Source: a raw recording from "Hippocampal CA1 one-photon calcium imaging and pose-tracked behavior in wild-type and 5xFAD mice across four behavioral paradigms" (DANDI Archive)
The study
A collection of one-photon calcium recordings from dorsal hippocampal CA1 with tracked behaviour, in open fields and a contextual fear task. It is meant for asking how CA1 cells represent place, movement, objects and context across days, genotypes and treatments.

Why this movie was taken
It is a routine recording, not chosen for what it shows. Wild-type male mouse H31, 8 months old, freely explores a 44 x 44 cm arena with four fixed objects, day 3 of 4. Neurons express GCaMP6s (AAV, CAG promoter; brighter when calcium rises), viewed through a GRIN lens. Left: fluorescence, fixed contrast. Right: dF/F above each pixel's 30th percentile, with diffuse background change subtracted (black 0, white +70.1%), so field-wide changes show only on the left. The clip spans 59.52 s, starting 252 s into the session; 169 frames, each averaging 7 raw frames (about 0.35 s). Pixels 2.53 µm. Rigid motion correction only; lossy compression leaves blocky texture. Scored behaviour: object 1 at 0.0-0.7, 13.3-14.2, 14.6-16.2 and 17.7-18.6 s; object 3 at 19.8-20.3 s; object 2 at 46.5-48.0 s; rearing 14.0-14.6, 21.5-22.6 and 55.4-56.6 s; motionless 29.1-30.3 s. The behaviour video is not shown.

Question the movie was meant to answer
Which CA1 cells change fluorescence, when and where, and does this relate to the mouse's position, movement or object visits?

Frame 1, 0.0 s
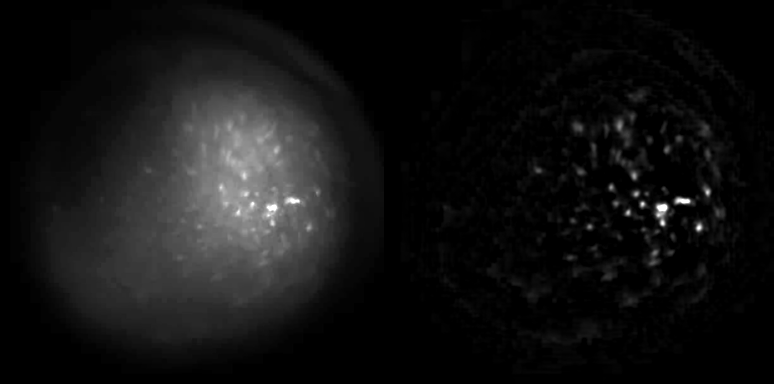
The GRIN lens looks into dorsal CA1, where pyramidal cell bodies pack into a thin layer among sparser interneurons. In other work, many CA1 pyramidal cells are place cells: CA3 and entorhinal inputs, gated by local inhibition, make them fire in bursts at particular locations, so only a small, changing subset is active at once. Spikes open voltage-gated calcium channels, and GCaMP6s brightens as it binds the incoming calcium. It fades over a second or more, so each spot reports recent firing rather than single spikes. The CAG promoter is not restricted to pyramidal cells, so a spot alone does not identify cell type. The recording asks whether these subsets follow the mouse's position, movement or object visits.

The mouse is now at object 1, and activity is sparse and uneven. A few cells dominate: a compact cluster and an elongated neighbour, probably adjacent somata merged by one-photon blur or a soma with a process, plus a separate soma nearby. Dozens of weaker spots surround them, while the broad glow on the left is mostly out-of-focus tissue fluorescence. The bright cells are well above their own baselines, but one frame cannot show whether calcium is rising or decaying, nor link them to the object.

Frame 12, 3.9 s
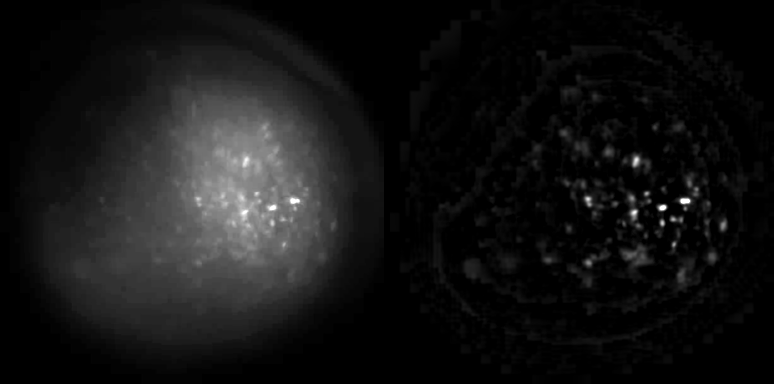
The active ensemble is partly turning over, with some cells falling silent while others start firing. The separate soma peaks around 0.7 s, as the object 1 visit ends, then fades over about two seconds, as expected when firing stops and calcium is pumped out while GCaMP6s releases it. Many weaker cells brighten with it until about 1.4 s and then dim. From about 2.1–2.5 s, a cell beside the compact cluster and another farther off become bright, the second still strong now, so calcium entry in these cells begins after the visit.

The elongated neighbour dims and then brightens again, probably from renewed spiking, while the cluster shrinks to a compact soma with a weaker spot beside it. Their opposite courses favour separately driven cells. This turnover would fit a mouse moving between place fields, but without its position, changing local inhibition or speed are alternatives, and slight focus shifts could contribute to the weaker changes.

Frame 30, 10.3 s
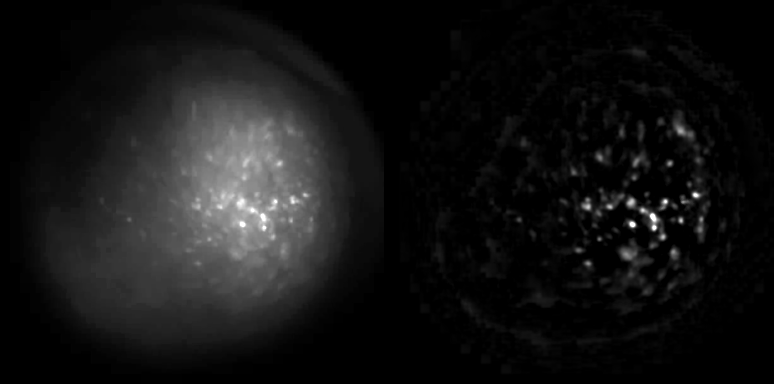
The active ensemble turns over in two steps, separated by about two to three seconds of relative stability. By 5.0 s, calcium rises in a cell beside the elongated neighbour and in two somata on the opposite side of the active region; by 6.0 s, an isolated soma lights up sharply. These cells stay bright until about 8 s, while the elongated neighbour and compact soma decline. The isolated soma then fades over several seconds, slow enough to suggest some continued spiking on top of GCaMP6s decay.

From 8.5–8.9 s, another soma switches on, and by 10.3 s a short chain of nearby cells joins it as most of the earlier group dims. The mouse scarcely moves from 4 to 8 s (1 cm/s or less on average, by the wall), so successive place fields explain the first step poorly. The second follows entry into a corner at 8.0 s and slow walking (2–3 cm/s), where place-field activation is plausible. No object contact or rear is scored, so neither step needs one. Close neighbours in CA1 have fields no more alike than distant cells (PMC12933062), so the chain may be chance or share local input. Weak spots also change across the field at 10.3 s, so a small focus shift probably contributes to those.

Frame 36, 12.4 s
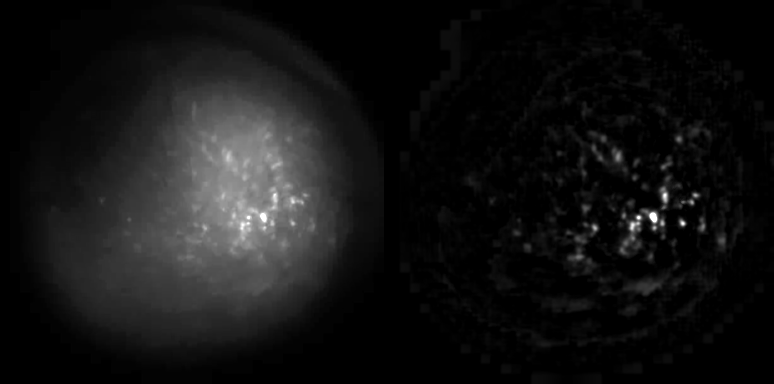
The chain of cells lights up together by 10.3 s but does not stay active as a unit. One member keeps gaining calcium, becoming clearly the brightest by 11.3 s and still dominating at 12.4 s, while the member below it declines steadily. That divergence argues against one sustained input driving the whole chain and favours separately tuned neighbours. Such sustained brightness over two seconds probably means repeated bursts, since GCaMP6s sums closely spaced spikes.

The soma next to the chain holds until about 11.7 s and has only begun to fade by 12.4 s, as several small spots brighten around it. On the other side, one soma brightens by 11.3 s and a vertically elongated cell by 11.7 s; both remain active, so recruitment is staggered rather than synchronous. The elongated cell rises as the mouse leaves the corner for the central zone (11.7 s) at 3–4 cm/s, so these cells could be signalling the place or the approach to object 1, contacted from 13.3 s; a single crossing cannot tell. The streaky patch appearing only at 12.4 s is more ambiguous, possibly a focus shift or out-of-focus processes.

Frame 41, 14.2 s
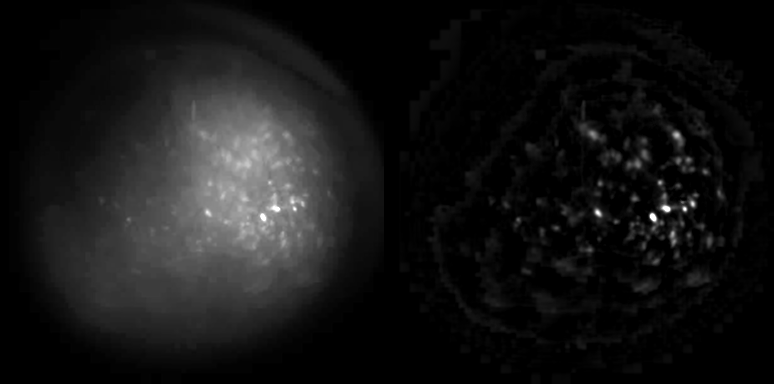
CA1 adds a new set of active cells near the end of the object 1 visit, on top of one cell that keeps firing. The dominant soma stays bright from before the visit (13.3 s) until 14.2 s, shrinking only slightly. It probably kept bursting, and its early onset means contact did not start it. The small cells beside and below it mostly lose calcium, widening that contrast.

At 13.8 s a neighbour at the base of the vertically elongated cell begins to brighten. By 14.2 s it is strong, as are an isolated soma across the active region and two small cells beyond the neighbour. Such steep rises suggest bursts. Rearing is scored from 14.0 s, so object, place and posture cannot be separated.

The streaky patch was not confined to 12.4 s: it persists, its strongest part shifting gradually, so out-of-focus cells or processes are plausible. Focus change with head movement could still explain its blur and many weak spots.

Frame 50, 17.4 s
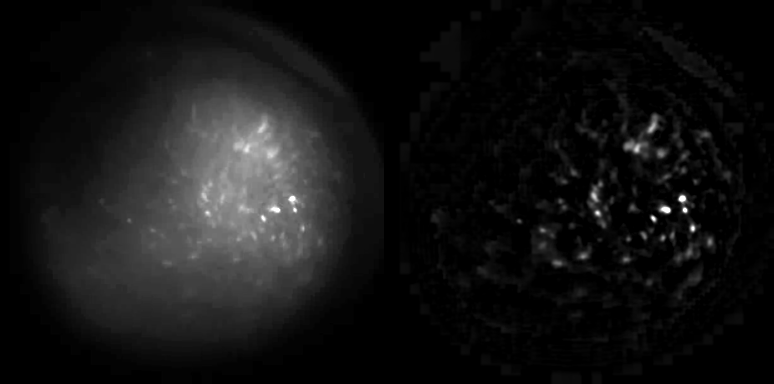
CA1's strongest activity shifts across a small group of neighbouring cells while the mouse re-engages object 1. The isolated soma across the field stays bright until 15.2 s, then fades within about a second, and the long-dominant soma shrinks more slowly. Meanwhile one of the two small cells beyond its neighbour stays active, and a soma just above it rises from faint at 14.9 s to very bright by 15.2–15.6 s.

The neighbour dims after 14.2 s, then brightens again by 16.3 s, a second calcium rise that GCaMP6s decay cannot produce and that probably reflects a new burst. It and the new soma stay bright through 17.0 s, after contact ends at 16.2 s, so continuous contact is not needed. A place field beside the object fits, though lingering calcium and posture also could contribute.

By 17.4 s a small soma below this group joins in. The blurred patch appearing abruptly elsewhere could be out-of-focus cells or processes, or a focus shift.

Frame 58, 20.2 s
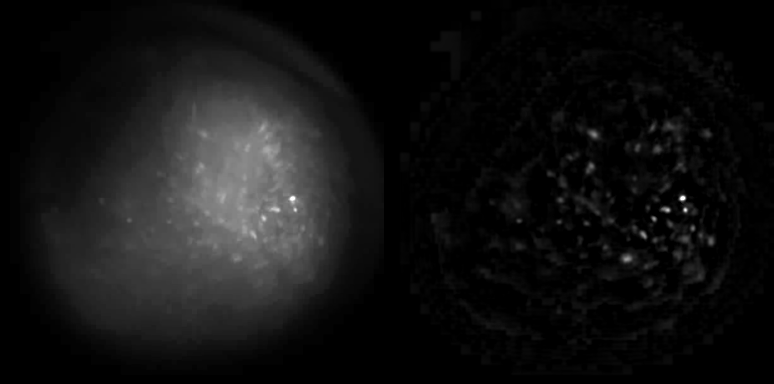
CA1 recruits another ensemble during the last object 1 visit, then quiets as the mouse moves on to object 3, while one soma stays active throughout. By 18.4 s a broad, soft-edged cell across the active region has switched on; it holds until about 19.1 s and fades. A soma below it brightens by 18.8 s, and another at the lower edge of the active region climbs more slowly, still glowing at 20.2 s. These staggered courses favour separately driven cells.

The re-brightened neighbour and the small soma below the group lose calcium over about two seconds, as expected when bursting stops. The soma recruited at 15.2 s instead remains very bright, so it probably kept firing. Its persistence into object 3 contact weakens the idea of a compact place field beside object 1; a broad field or a movement-related signal remains possible.

Many cells dim together by 19.8 s, perhaps from reduced drive, though a focus shift could contribute.

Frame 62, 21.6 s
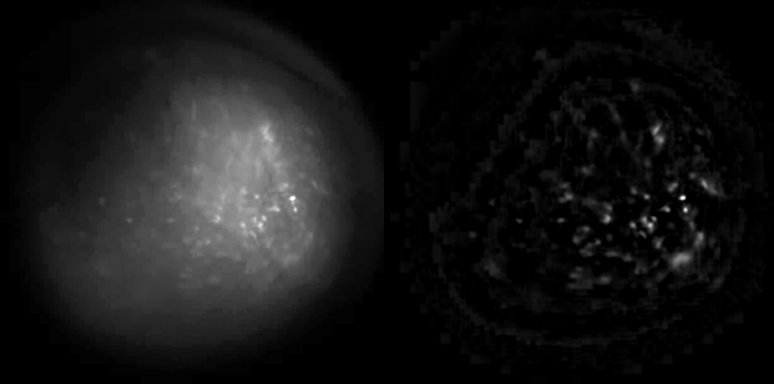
CA1 assembles a new local cluster of active cells after the mouse leaves object 3, while one soma keeps its high calcium. From 20.5 s two small adjacent cells brighten below the long-active group; a third joins beside them by 21.3 s and another by 21.6 s, as an older neighbour fades. This staggered recruitment fits separate bursts better than one common input. A soma nearer the middle of the active region instead rises within a frame at 20.5 s and fades over the next second, as after one brief burst, and the lower-edge soma continues its decline.

The soma recruited at 15.2 s and a small cell below it stay bright. Over six seconds of elevation implies continued spiking; a broadly tuned pyramidal cell or an interneuron is possible.

At 21.6 s, just after rearing begins, blurred patches strengthen in separate places, one near the lower margin. Rearing-related firing is possible, but head movement shifting focus is at least as likely.

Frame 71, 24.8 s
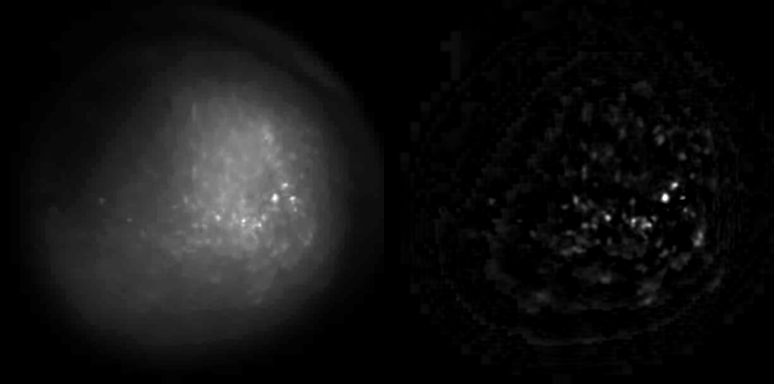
A neighbouring soma takes over CA1's strongest activity during the rear, and a wider ensemble then engages briefly before quieting. The soma beside the one active since 15.2 s begins to rise at 22.0 s and is the brightest by 22.3 s, with rearing scored until 22.6 s. The older cell starts to fade just before this and declines gradually, to about half its signal by 24.8 s, so it tapers rather than being cut off as its neighbour starts. Their different courses favour separate drive. A soma farther up brightens by 22.7 s and fades over two seconds, probably after a short burst.

By 23.4 s, calcium rises in a cell just above the new dominant soma, in the local cluster and in cells across the active region. Most hold until 24.1 s and dim by 24.8 s, but the dominant soma and the cell above it stay bright, probably through continued spiking. No object contact is scored. The dominant soma starts before the mouse leaves the central zone (22.7 s), so the rear or the approach to the wall fits its onset better than the new zone itself.

The blurred lower patch persists at 22.7 s and then weakens, and the lens rim brightens with the rear, so focus shift remains plausible and could contribute to the broader dimming.

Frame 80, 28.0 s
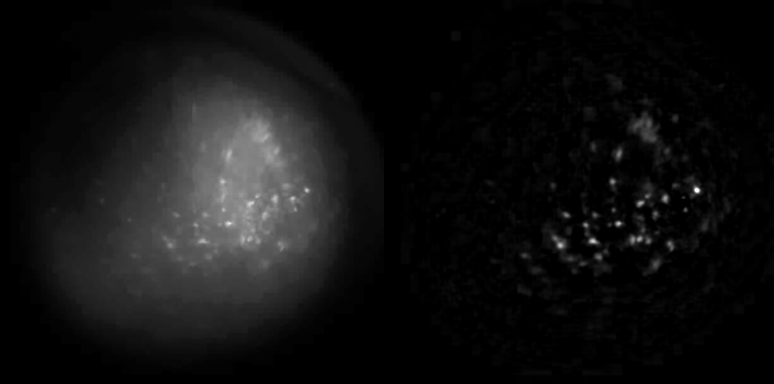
CA1 replaces its dominant cell and recruits a different, smaller ensemble as the mouse runs to the wall and then almost stops. The mouse makes its fastest move of the clip at 24–26 s (7 cm/s on average, by the wall from 24.8 s), then averages under 0.5 cm/s. The cell above the old dominant soma fades by 25.5 s, and that soma loses calcium more gradually, suggesting tapering spiking. A soma farther out, still weak at 25.5 s, becomes the brightest by 26.2–26.9 s and remains so at 28.0 s, probably through repeated bursts.

Recruitment is staggered elsewhere: a soma across the active region peaks near 25.9 s, one nearer its middle peaks around 26.2–26.9 s, and a close pair of cells strengthens by 26.9 s and stays active. By 28.0 s the first two have faded while another soma near the first brightens. Cells starting around 26 s could mark the place reached or the halt itself; those joining by 28.0 s do so with the mouse nearly still, so crossing new place fields is unlikely for them.

A diffuse patch grows from 25.5 s and persists as blurred patches near the lower margin fade. That local persistence favours out-of-focus cells or processes over a brief focus shift, without excluding one.

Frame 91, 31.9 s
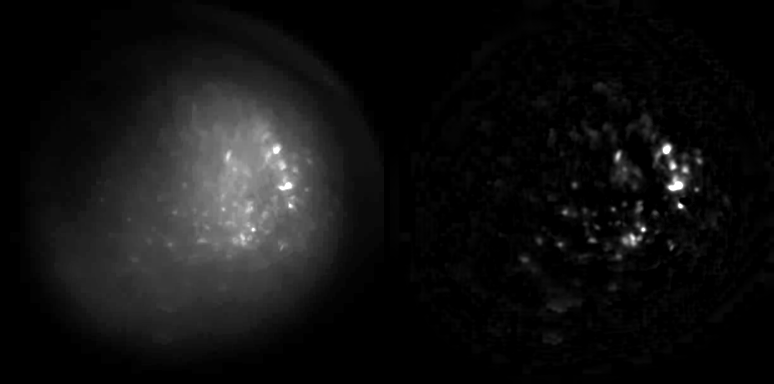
CA1 falls to its quietest while the mouse is nearly still by the wall, then a group of neighbouring cells fires strongly together. From 28.7 to 30.5 s the ensemble thins gradually: the dominant outer soma and many cells across the active region lose calcium, with only modest recruitment in a small cluster near the outer soma. The scored stop is 29.1–30.3 s, but the mouse has averaged under 0.5 cm/s since 26 s, so the thinning lags the halt by some three seconds. In other work, many place cells fire less when animals stop; reduced movement-related drive plus slow GCaMP6s decay is plausible.

Between 31.2 and 31.9 s several cells in that cluster become the brightest in the field, two of them from spots already faintly visible, most of the rise falling within one frame at 31.5 s. The elongated cell and a group at the lower edge also rise, the latter having begun by 31.2 s. The mouse still averages only about 1 cm/s, so entry into new place fields is an unlikely cause. Bursts shared during rest, as in a sharp-wave ripple, or cells tuned to the resting place are better candidates; neither is resolved here. New blurred patches suggest some focus shift, but it is unlikely to explain such strong local brightening alone.

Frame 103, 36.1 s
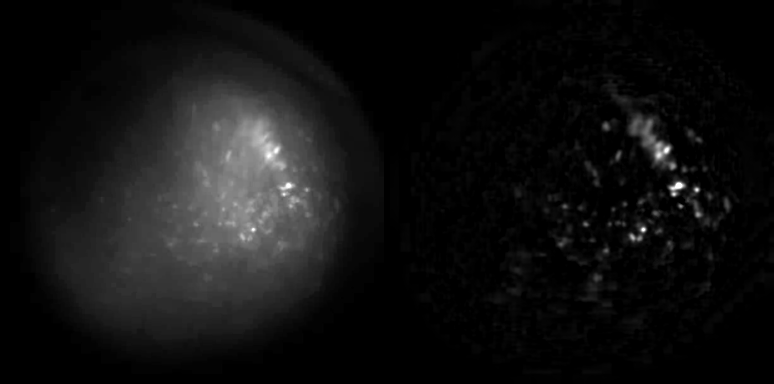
CA1 keeps part of the post-stop ensemble active for four seconds although the mouse hardly moves, then adds a new patch of activity as the rest winds down. The broad soma in the cluster stays very bright throughout, probably through repeated bursts, while a companion at its edge fades within about two seconds, as do the soma above and the elongated cell more slowly. A single sharp-wave ripple, typically about a tenth of a second, would not sustain this. Nor would running, since speed averages about 1 cm/s by the wall. In other work, a subset of CA1 cells fires at one particular place while the animal is immobile (PMC5576488), which this cell could resemble; repeated ripples or an interneuron are alternatives.

Other cells take shorter turns. Several small somata between the cluster and the lower-edge group brighten by 32.6 s and weaken by 34.0 s; a thin cell across the active region is strongest around 33.3–34.0 s.

By 35.4 s an isolated soma lights up, then fades. By 36.1 s a lower-group soma brightens sharply, as do a neighbour of the upper cluster soma and the faint diffuse patch beyond it. That patch probably reflects out-of-focus cells or processes firing, though the transient blurred streak at 35.4 s leaves a focus shift possible.

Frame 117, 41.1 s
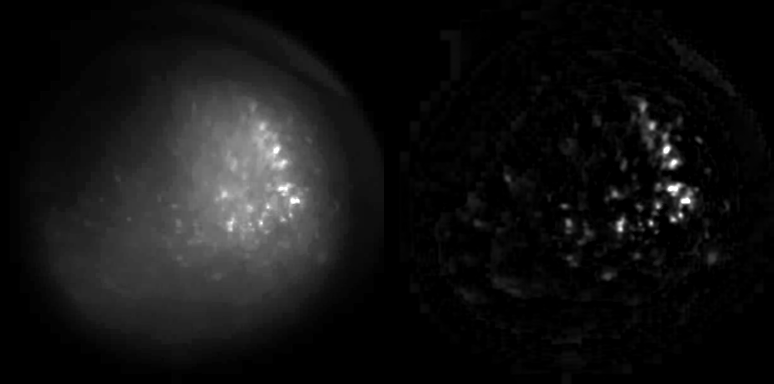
CA1 lets most of the post-stop ensemble wind down, then recruits many neighbouring cells within about a second. The diffuse patch beyond the upper cluster soma stays active and peaks with that soma at 38.6 s, then fades through 40.4 s. The lower-group soma loses calcium by 37.9 s, and a soma beside that group brightens sharply at 38.6 s, so activity passes between close neighbours. The broad soma dims by 40.4 s, ending nearly nine seconds of strong signal, probably as bursting tapers.

At 40.7 s a soma about 40 µm away lights up, matching the opening's elongated neighbour in place and shape, so probably the same cell firing again. By 41.1 s a cell touching the broad soma rises too, while the broad soma itself keeps declining; several cells below, the soma below the upper cluster soma and small cells across the lower active region also brighten. The mouse stays by the wall at about 1 cm/s or less, so a shift to new place fields explains this poorly; bursts shared during near-immobility are possible. However, the patch now resolves into separate spots as the lens rim brightens, supporting the out-of-focus-cell reading and suggesting a focus shift exaggerates this synchrony.

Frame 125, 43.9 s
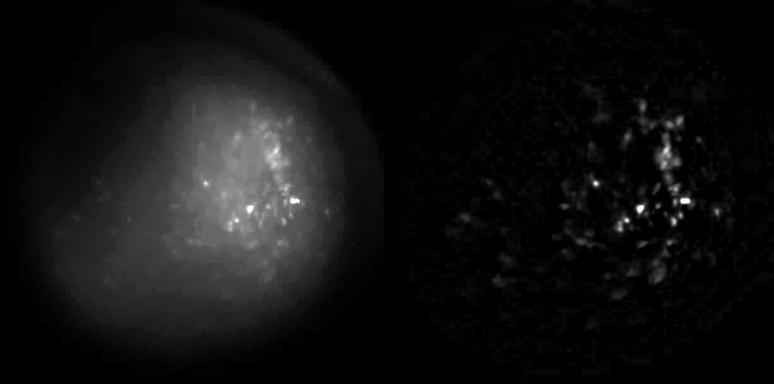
CA1 narrows its broad burst of activity to fewer cells, then recruits new ones one at a time. Calcium stays high at 41.5 s in the soma that lit up at 40.7 s, the probable elongated neighbour of the opening, and in the cells around it. Most of these neighbours and the chain above then fade by 42.5 s, while that soma keeps brightening and becomes the brightest, now as a compact spot. It outlasts its neighbours by over a second, so it probably kept bursting under its own drive. The old broad soma does not recover.

Toward the middle of the active region, a soma faint at 42.2 s strengthens sharply by 42.9 s and holds. By 43.9 s a small soma near it and an isolated soma farther across switch on while most other cells stay steady, making new bursts likelier than a focus change.

By 42.9 s the chain's separate spots merge back into a blurred patch, supporting the earlier suspicion that a focus shift exaggerated the synchrony. No object contact, rear or stop is scored, and the mouse averages about 1 cm/s by the wall. Cells are therefore exchanged with little change of place, which points to local inputs, small head or body movements, or rest-related firing rather than a run through place fields.

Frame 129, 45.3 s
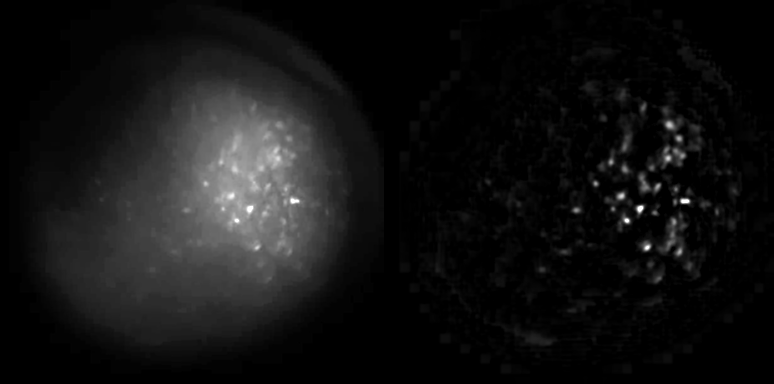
CA1 keeps three cells strongly active while recruiting others in stages, then many at once, about a second before the scored object 2 visit at 46.5 s. Calcium stays high in the soma dominant since about 42 s, the soma toward the middle and the small soma beside it, which brightens further. More than two seconds of signal in the middle soma probably means repeated bursts. The isolated soma instead dims by 44.6 s, as after a brief burst.

A thin, elongated structure, perhaps a process or an out-of-focus cell, strengthens by 44.3 s. A soma just below it appears at 44.6 s, peaks at 45.0 s and fades, a separate course that favours its own drive.

By 45.3 s a lower soma rises steeply from a faint spot, and several cells around the middle soma join it. The mouse is still by the wall and averages about 1 cm/s, so if this recruitment relates to object 2 it comes before or at the start of the approach. The upper blurred patch again resolves into spots as the lens rim brightens, so a focus shift, perhaps from the head beginning to move, probably exaggerates this recruitment, as suspected at 41.1 s.

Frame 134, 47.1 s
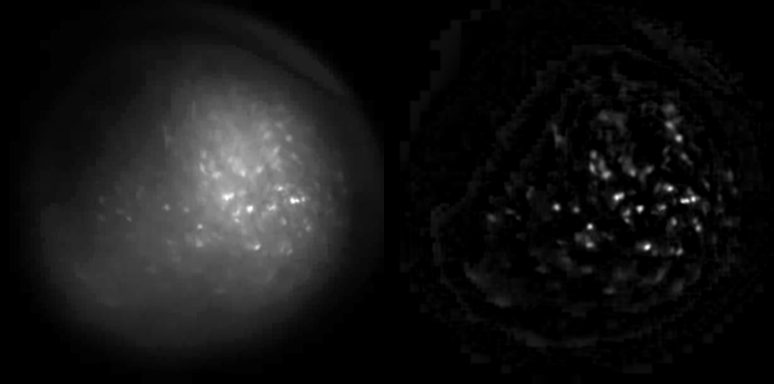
CA1 shifts its activity toward cells on the far side of the middle soma as the mouse leaves the wall for the central zone (46.1 s) and reaches object 2 (46.5 s). The lower soma that rose at 45.3 s stays strong while the spots around it change and dims only slightly by 47.1 s, so real firing probably drove its rise, even if focus exaggerated others. The cell that had joined the burst beside the old broad soma at 41.1 s fires again by 45.7 s and peaks around 46.1–46.4 s, before contact, while the upper chain fades, the small soma beside the middle one loses calcium and the soma dominant since about 42 s slowly declines.

By 46.4 s a small group above the middle soma and a soma below it emerge; both strengthen by 46.8 s, and another soma nearby becomes clear only at 47.1 s. Such staggered rises suggest separate bursts, and unlike the earlier turnover by the wall they coincide with a real change of place, so fields along the approach or at the object are plausible. However, faint spots across the dimmer half and contour-like bands appear from 46.1 s, so tissue movement or a focus shift could contribute.

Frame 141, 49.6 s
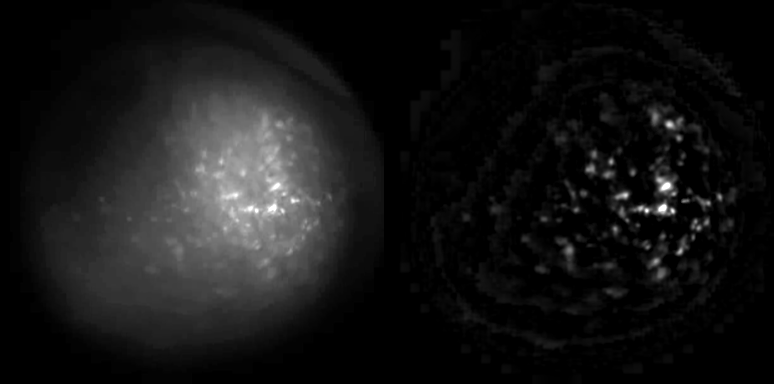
CA1 replaces the ensemble active at object 2 with a new one around and after the end of contact (48.0 s), and two neighbouring somata come to dominate. The lower soma loses calcium from 47.8 s and is faint by 48.9 s, as expected when bursting stops. A small group across the active region brightens at 47.5 s and fades after 48.2 s, a brief turn during contact.

Near the cells that were bright before contact, a cluster of spots strengthens by 47.8 s, and one elongated soma emerges from it by 48.9 s and keeps brightening. A row of cells below it lights up from 48.2 s; its far member is modest at 49.2 s, then rises steeply to rival that soma at 49.6 s. These staggered rises suggest separate bursts, perhaps as the mouse leaves the object for new place fields.

The upper patch resolves into bright spots by 48.9 s, as thin branching structures, probably processes or vessel edges, appear elsewhere. A focus shift therefore probably contributes to the wider change, but explains the late, local rise less well.

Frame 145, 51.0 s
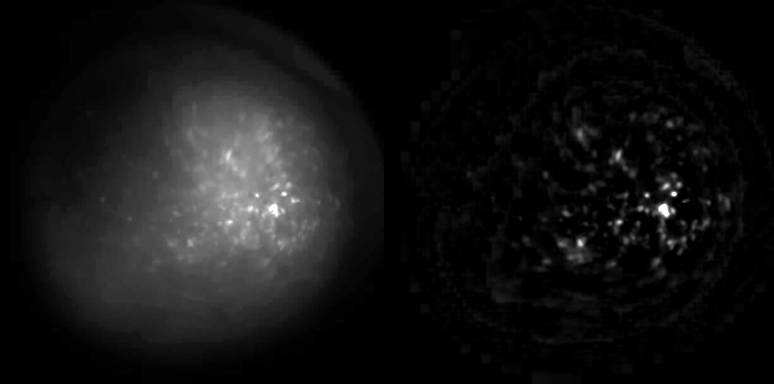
CA1 concentrates its activity into one soma as its former rival winds down. The far member of the row keeps gaining calcium after 49.6 s and is clearly dominant by 50.3 s. It lies where the compact soma shone in the first eight seconds, so this is probably the same cell firing again rather than a new one. The mouse re-enters the wall zone at 50.3 s and was also by the wall at the start, so a shared place is possible, though two occasions cannot establish a field. The signal holds at 51.0 s, probably through repeated bursts, though its broadened, irregular outline may include an adjacent active cell. The elongated soma above it fades steadily from 50.0 s while a small soma between them, faint at 49.6 s, becomes bright by 50.3 s and holds. These opposite courses in close neighbours favour separate drive, and this late recruitment, more than two seconds after object 2 contact, fits a new place or movement state better than the object itself.

Most of the row and the upper spots dim by 50.7 s. Toward the upper middle, an elongated cell emerges at 50.7 s and strengthens by 51.0 s, when a small lower soma also brightens. New bursts are possible, but the lens rim dims and blurred patches change shape, so a returning focus shift probably contributes to this wider turnover.

